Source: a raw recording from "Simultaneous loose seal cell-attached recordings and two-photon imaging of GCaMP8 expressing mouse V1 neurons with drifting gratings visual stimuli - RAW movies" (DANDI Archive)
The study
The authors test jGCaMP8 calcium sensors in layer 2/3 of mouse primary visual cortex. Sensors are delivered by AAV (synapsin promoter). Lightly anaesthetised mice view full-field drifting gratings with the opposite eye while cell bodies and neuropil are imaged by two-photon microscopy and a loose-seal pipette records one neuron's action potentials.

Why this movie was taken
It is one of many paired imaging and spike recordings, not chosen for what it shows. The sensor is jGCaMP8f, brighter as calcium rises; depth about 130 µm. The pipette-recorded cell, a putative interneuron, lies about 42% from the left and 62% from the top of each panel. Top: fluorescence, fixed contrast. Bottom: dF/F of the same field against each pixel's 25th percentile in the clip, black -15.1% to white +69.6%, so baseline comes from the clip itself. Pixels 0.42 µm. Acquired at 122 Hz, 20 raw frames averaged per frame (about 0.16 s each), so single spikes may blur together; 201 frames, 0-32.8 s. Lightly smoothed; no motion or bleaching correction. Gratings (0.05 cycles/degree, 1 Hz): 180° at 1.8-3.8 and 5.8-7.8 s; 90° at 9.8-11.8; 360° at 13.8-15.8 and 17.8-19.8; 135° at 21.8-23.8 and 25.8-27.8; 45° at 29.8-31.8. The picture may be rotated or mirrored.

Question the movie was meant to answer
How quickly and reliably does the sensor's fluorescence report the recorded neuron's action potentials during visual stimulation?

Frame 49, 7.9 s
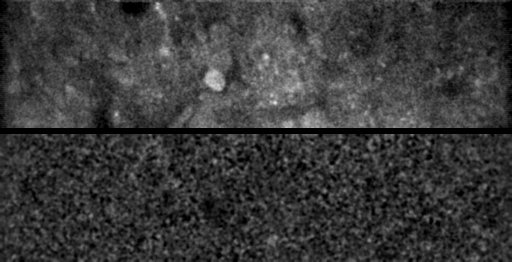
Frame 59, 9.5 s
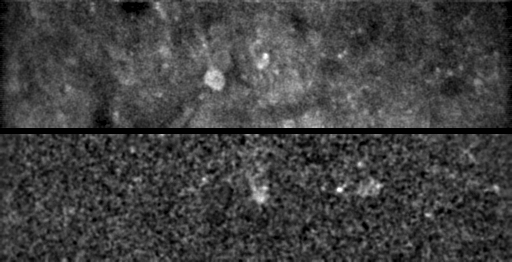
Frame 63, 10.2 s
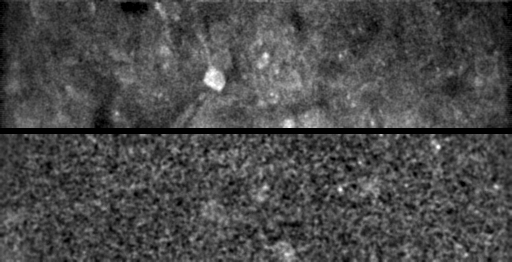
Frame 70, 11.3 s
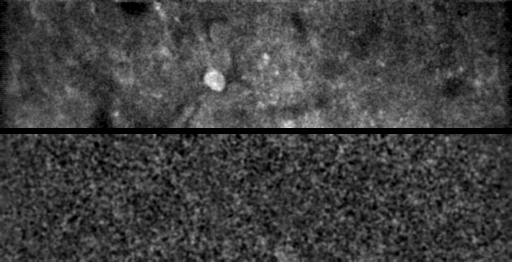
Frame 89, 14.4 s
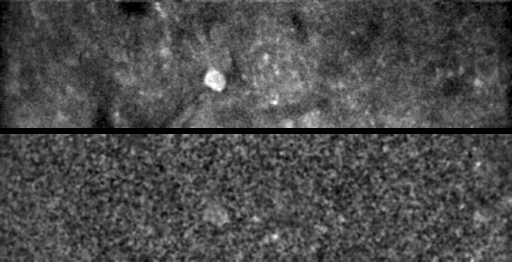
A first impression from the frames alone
The lowest spike counts fall in the last second of gratings and are followed by a rate increase in gray. From the notes: the three lowest listed one-second counts are 7 (7-8 s), 7 (11-12 s) and 0 (27-28 s). Each bin mostly covers the final second of a grating (second 180°, 90°, second 135°). The following gray seconds give 24, 47, and 9 then 28 spikes. The notes called the cell untuned and its bursts spontaneous; a delayed suppression with rebound would also look like that. Counter-evidence: the second 360° keeps 30 per second to its end and falls afterwards, and the first 180° ends with 18 followed by 15. Inference: gratings may build inhibition of this interneuron over a second or more, with release at offset, but eight presentations during slow state changes could give this by chance.

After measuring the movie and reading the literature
Interneuron slows late in gratings; rebound unproven
In half a minute of recording, one putative inhibitory cell in mouse visual cortex fired least near the end of moving-stripe patterns (below its rate just before them in six of eight, equal in two), but the claimed rebound afterwards was not established, and calcium suggests the low rates may simply follow a brief response to the start of the stripes.

The question is whether one putative interneuron is suppressed late in gratings and released when they end. Two tests that would settle it could not be run: fine spike histograms over all trials of this cell, and a measure of its inhibition. A third, the rebound, came out against the claim: the gray second exceeds the late second in five of eight gratings, p=0.38, with much of the mean from one 47-spike second.

The dip itself is there. The last-second bins average 14.2 spikes against 22-24.5 in other phases and contain the three lowest counts. Six of eight are below the bin before the grating, two equal, none above (p=0.027). A within-cycle shuffle gives p=0.033 after allowing for choosing the phase afterwards; a surrogate preserving autocorrelation gives 0.058. This is moderate evidence from eight trials of one cell.

The soma's calcium signal, which predicts held-out spike counts with r=0.92-0.98, rules out missed spikes or motion as the main cause; shifts stay under one pixel. At half-second resolution it suggests another shape: inferred rate rises from about 18 to 31 spikes/s in the first half second of eight of eight gratings, then falls to about 14 before offset and returns to 19-21. The rise survives reasonable neuropil factors (p 0.005-0.026), but weakens at an extreme factor. It is not confirmed in the one-second spike bins, where only five of eight rise (p=0.40), though those bins start 0.2 s late and include the decay. In calcium the late rate is not reliably below the pre-grating rate (p about 0.25). So calcium favours an onset response that decays, spike counts favour some undershoot, and neither establishes release.

State also matters. The silent second at 27-28 s coincides with the lowest field fluorescence of the clip; the 7 s and 11 s dips do not coincide with a field minimum. Light anaesthesia is known to give field-wide neuropil correlations.

No other movie opened holds an interneuron or this cell. Field signals late in gratings are not generally reduced. The short excerpt and one-second bins could produce or hide such patterns; the electrical counts exclude image averaging as the source of the dip.

The source paper uses these cells to test the sensor; no passage I found plots their grating-aligned rate. Onset transients that settle lower are known in stationary mouse V1 (PMC11289260). I give onset response plus decay on drifting state 50%, delayed suppression 22%, chance 20%. Only a below-gray dip in one cell would be left as new. Aligning all trials of this cell is the decisive check.

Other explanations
1) Delayed inhibition built by gratings, with release at offset (first reader): about 22%. For: late spike bins below pre in 6/8, 0/8 above, p=0.027; phase-corrected within-cycle p=0.033. Against: rebound 5/8, p=0.38; calcium late versus pre p about 0.25; 2/8 gratings show no drop below the preceding bin; mechanism never measured.
2) Chance with slow state changes: about 20%. For: one cell, 8 trials, phase chosen after looking (AAFT best-phase p=0.058), several tests run, 27-28 s pause is field-wide. Against: 8/8 calcium onset rise.
3) Firing locked to the 1 Hz drift: about 5%. Phase consistency 0.72 in gratings, 0.46 in gray, but an onset transient gives the same alignment.
4) Imaging or spike-detection artefact: under 3%. Two independent signals agree (held-out r 0.92-0.98); the modest correlation of F with sharpness (0.41) is noted and could itself come from bright active structures.
Power: an imposed 50% late suppression is found in 86% of surrogates, 30% in 42%, so a weak effect could be missed.

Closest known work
Nearest: PMC11289260 (opened by passages): V1 units in stationary mice respond with a large onset transient that quickly falls to a lower steady rate, often dipping below baseline after offset. Same: onset peak then decay. Different: awake, moving dots, 1 s, populations; the post-offset dip is opposite to the claimed rebound. Left as new: only a dip below the gray rate late in a 2 s grating in one putative interneuron, unproven.
PMC5519560 (opened by passages): neuropil correlations in V1 are coherent across the field and stronger under light anaesthesia; supports shared state.
PMC6509281 (opened by passages): PV cells in up/down states, anaesthetised S1, urethane; PV cells can fire in down states.
PMC3789212 (opened by passages): contrast adaptation in mouse V1, 60 s adaptors and contrast ramps; not shown for interneurons.
PMC4537103 (opened by passages): late reactivation 0.4-2 s after a 17-50 ms grating flash in awake V1; resembles a rebound but follows a flash.
PMC6098074 (opened by passages): calretinin interneuron tuning; nothing matching in the passages read.
PMC12369306 (abstract only): optogenetic rebound in anaesthetised V1.

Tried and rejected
Motion and saturation as causes of the dips. Neuropil contamination: factors 0-2 tried; onset rise weakens only at factor 2. Deconvolution constant 0.7-3 s, smoothing on/off, half-frame offset: onset rise kept, late-below-pre and rebound non-significant in all of them. General late-grating network suppression: not seen. 1 Hz locking: not separable from an onset transient. Confirming the onset rise in 1 s spike counts: failed, 5/8, p=0.40. My first draft called the dip unsupported; the paired spike test (p=0.027) goes against that and is now stated. No correction was made across all the tests run.
Processing: the 1 s spike bins straddle grating edges (0.2 s into gray) and can hide an onset response; 20-frame averaging, smoothing and deconvolution can smear rate by a few tenths of a second. The 32.8 s excerpt (raw frames 13-4032 of 19520) gives only 8 trials and could by itself yield the pattern. Averaging cannot have made the low counts, which are electrical.

